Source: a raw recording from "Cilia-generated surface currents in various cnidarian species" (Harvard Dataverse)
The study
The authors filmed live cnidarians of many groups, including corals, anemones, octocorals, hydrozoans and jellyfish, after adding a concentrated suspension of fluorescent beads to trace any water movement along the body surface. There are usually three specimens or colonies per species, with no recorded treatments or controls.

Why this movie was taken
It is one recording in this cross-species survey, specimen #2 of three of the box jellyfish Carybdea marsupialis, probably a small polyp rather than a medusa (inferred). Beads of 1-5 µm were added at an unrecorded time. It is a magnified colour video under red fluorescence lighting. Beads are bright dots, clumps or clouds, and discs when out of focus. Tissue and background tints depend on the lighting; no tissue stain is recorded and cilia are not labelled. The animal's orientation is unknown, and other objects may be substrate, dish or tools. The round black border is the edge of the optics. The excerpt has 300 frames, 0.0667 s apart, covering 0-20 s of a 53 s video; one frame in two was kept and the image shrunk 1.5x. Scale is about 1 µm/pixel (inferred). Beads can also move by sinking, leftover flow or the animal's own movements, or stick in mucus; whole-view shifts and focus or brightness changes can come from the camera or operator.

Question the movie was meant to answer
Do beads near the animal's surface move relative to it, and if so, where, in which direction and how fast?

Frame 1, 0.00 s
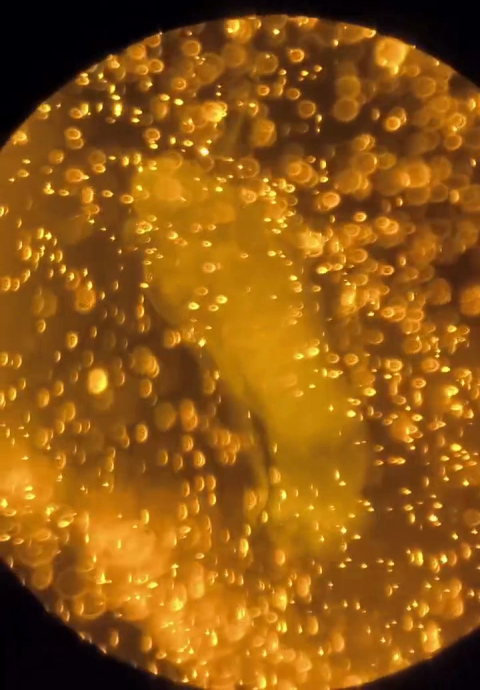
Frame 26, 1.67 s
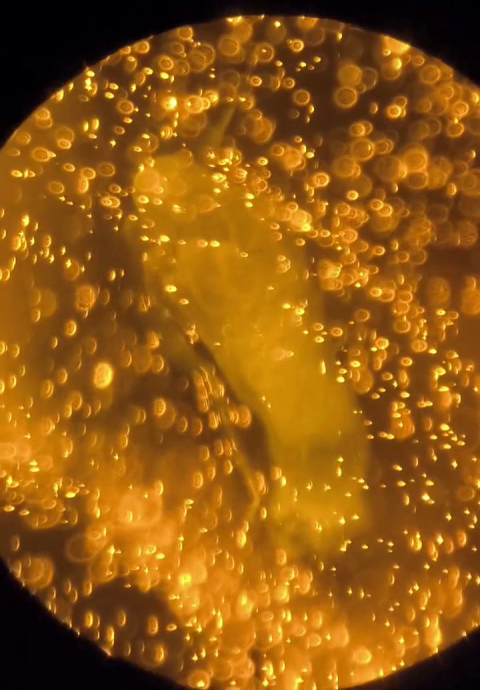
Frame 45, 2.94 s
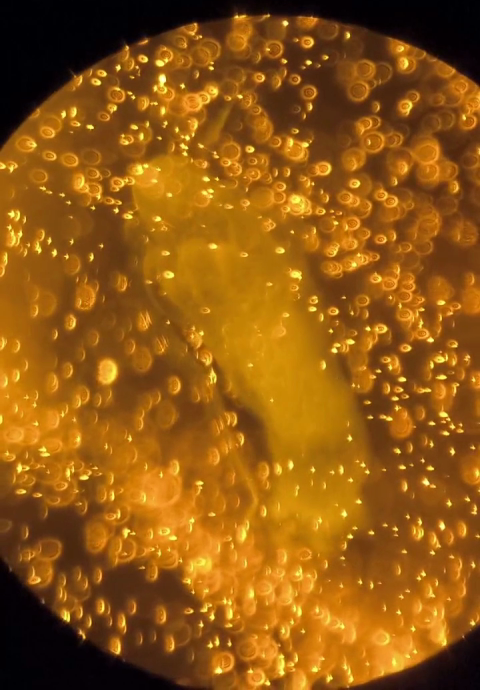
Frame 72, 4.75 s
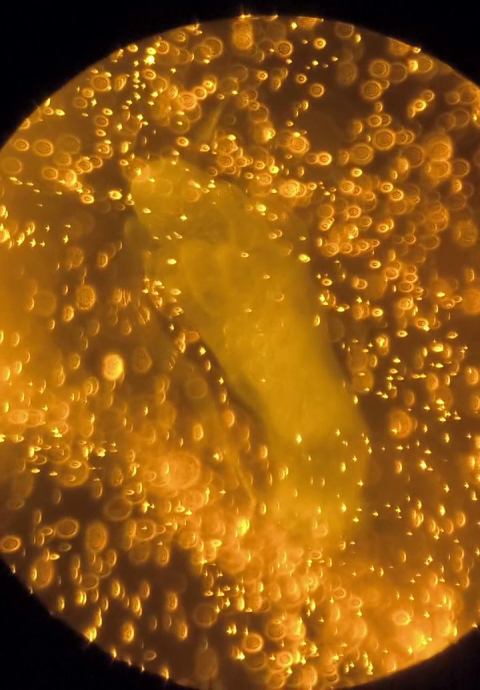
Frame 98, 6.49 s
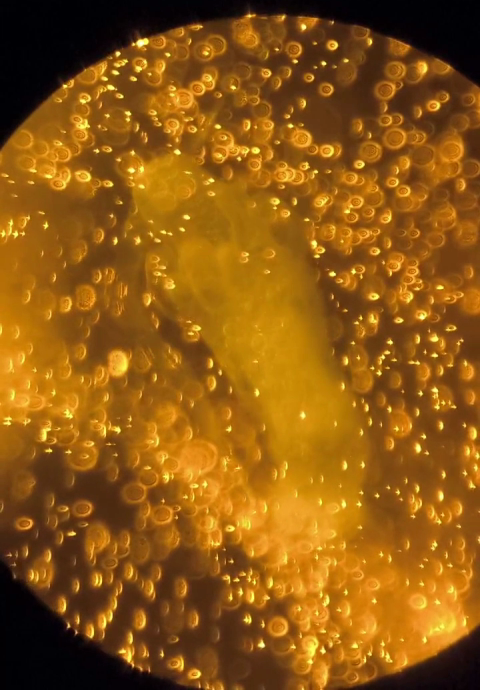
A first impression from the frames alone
Sustained directional surface stream in a probable box-jellyfish polyp, fastest beside the tissue. Seen in frames: for 20 s beads beside this half move toward the projecting end. They typically make 20-35 µm/s within about 20 µm of the outline, 50-70 µm/s at the shoulder and tip, and near zero beyond 110 µm on the lobed flank (inferred scale). Body length does not shorten. Established: a stream imposed from outside slows toward a no-slip wall, whereas a wall driven by cilia moves water fastest beside it. Inference: the epidermis pumps water along the body, possibly toward the mouth if the slender processes are tentacles. Cilia are not seen and bead depth is unknown, so depth differences could distort the profile.

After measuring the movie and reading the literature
Water streams fastest beside a box-jellyfish polyp
In three of three box-jellyfish specimens, probably polyps, water near the body moves faster than water farther away, which fits pumping by the animal's own surface; the study's authors already report this current for this species.

The decisive test is missing: none of these files contains an animal with arrested cilia, a dead animal or depth-resolved beads. What moves the water is therefore inferred; that it moves fastest near the body is seen.

The first reader described a steady bead stream beside the distal half of a still Carybdea marsupialis, probably a polyp. Tracking confirms it. Of 778 track segments within 30 um of the distal flanks, 754 head for the projecting end, and near beads outrun far beads in 12 of 12 time windows on each flank. On the lobed flank, median speed falls from about 31 um/s within 20 um to zero at 110-150 um, then reverses.

Several measurements narrow the claim. The quoted 50-70 um/s is the tail. The maximum often lies 10-30 um off the outline rather than at contact, and the basal left flank has no near-surface peak. Late in the excerpt the left stream slows while its far field speeds up. Scale and frame rate are inferred; the paper gives 24 fps.

Could the processing make this pattern? Moving the same outline elsewhere in the field gives near/far ratios around 1. The real ratios are 2.13, 2.61 and 1.87 in 3 of 3 specimens, each matched or beaten by one placement in over 320, though placements overlap. Subtracting the background velocity leaves the fall-off in all three. Specimen #1 is the weakest: few beads, a hand-drawn outline and one contrary sector. The images are projections and depth could distort speeds, but sharp and blurred beads agree. The excerpt covers only 20 of 53 s.

An outside stream should slow toward a still wall; here it quickens, and beads are drawn from several sides. Driving by the animal's surface is the best reading. Cilia as the motor and the outflow end as the mouth come from the paper, not from these pixels.

The paper, Koch et al. 2026 (PMC13111671, opened), already says this. Carybdea polyps carry currents from foot to tentacles and mouth, with a high-speed surface-associated layer and boundaries next to the polyp surface that move surrounding water mouthward. The Fig. 2 caption suggests it is plotted. Surface cilia were stained in another cubozoan, Tripedalia. In corals, ciliary arrest has been used to test such flows (PMC7200650).

What is left is a distance profile and, in one specimen, a weak one-sided return flow that may reflect the dish. The finding is real and correctly read, and it is the stated subject of the source paper.

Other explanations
1. Leftover stream from bead application (about 3% as main cause). For: a whole-view drift (median 0.53 px/frame upward) and a changing far field. Against: speed rises toward the body in 3 of 3 specimens and survives background subtraction.
2. Depth artefact, slow far beads lying nearer the dish floor (about 4%). For: depth is unknown, and many of the fastest beads project over the tissue (median 5 um from the outline). Against: sharp and blurred beads agree, the outline-shift null and reversed far flow. Absolute speeds may still be distorted.
3. Slow body motion or contraction (about 1%). Against: 20 s of one-way flow with a nearly fixed tip edge; tentacle movement was not measured.
4. Sinking, convection or camera shake (under 1%). Jitter reaches about 2.6 px per frame but is common to near and far beads and averages out over tracks.

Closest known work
PMC13111671 (opened): same species, same dataset, same direction, cilia named as the motor, fast surface layer noted. Left as new: only the measured fall-off with distance and the weak one-sided return flow, which its FTLE or stream plots may already show.
PMC7200650 (opened, selected passages): cilia-driven vortices in the coral Porites lutea, with particle velocimetry and reversible ciliary arrest by orthovanadate. Same kind of physics plus the causal control missing here; different animal and geometry.
Shapiro et al. 2014, coral vortical ciliary flows: cited in the source paper, not opened.

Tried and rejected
Pooling all beads round the outline flattened the peak in specimen #2 (14.6-18.0 near, 7.4 px/s far) because basal beads were mixed in. Phase correlation for body drift was dominated by passing beads (apparent 40 px tip shift, and 58 px for the rim) and was rejected for an axial edge profile. The automatic mask for specimen #1 swallowed the bead cloud and showed no near peak; a hand-drawn outline gave one, an analyst choice to bear in mind, since tested with shifted outlines. Other searches found no other paper on cubozoan polyp currents.

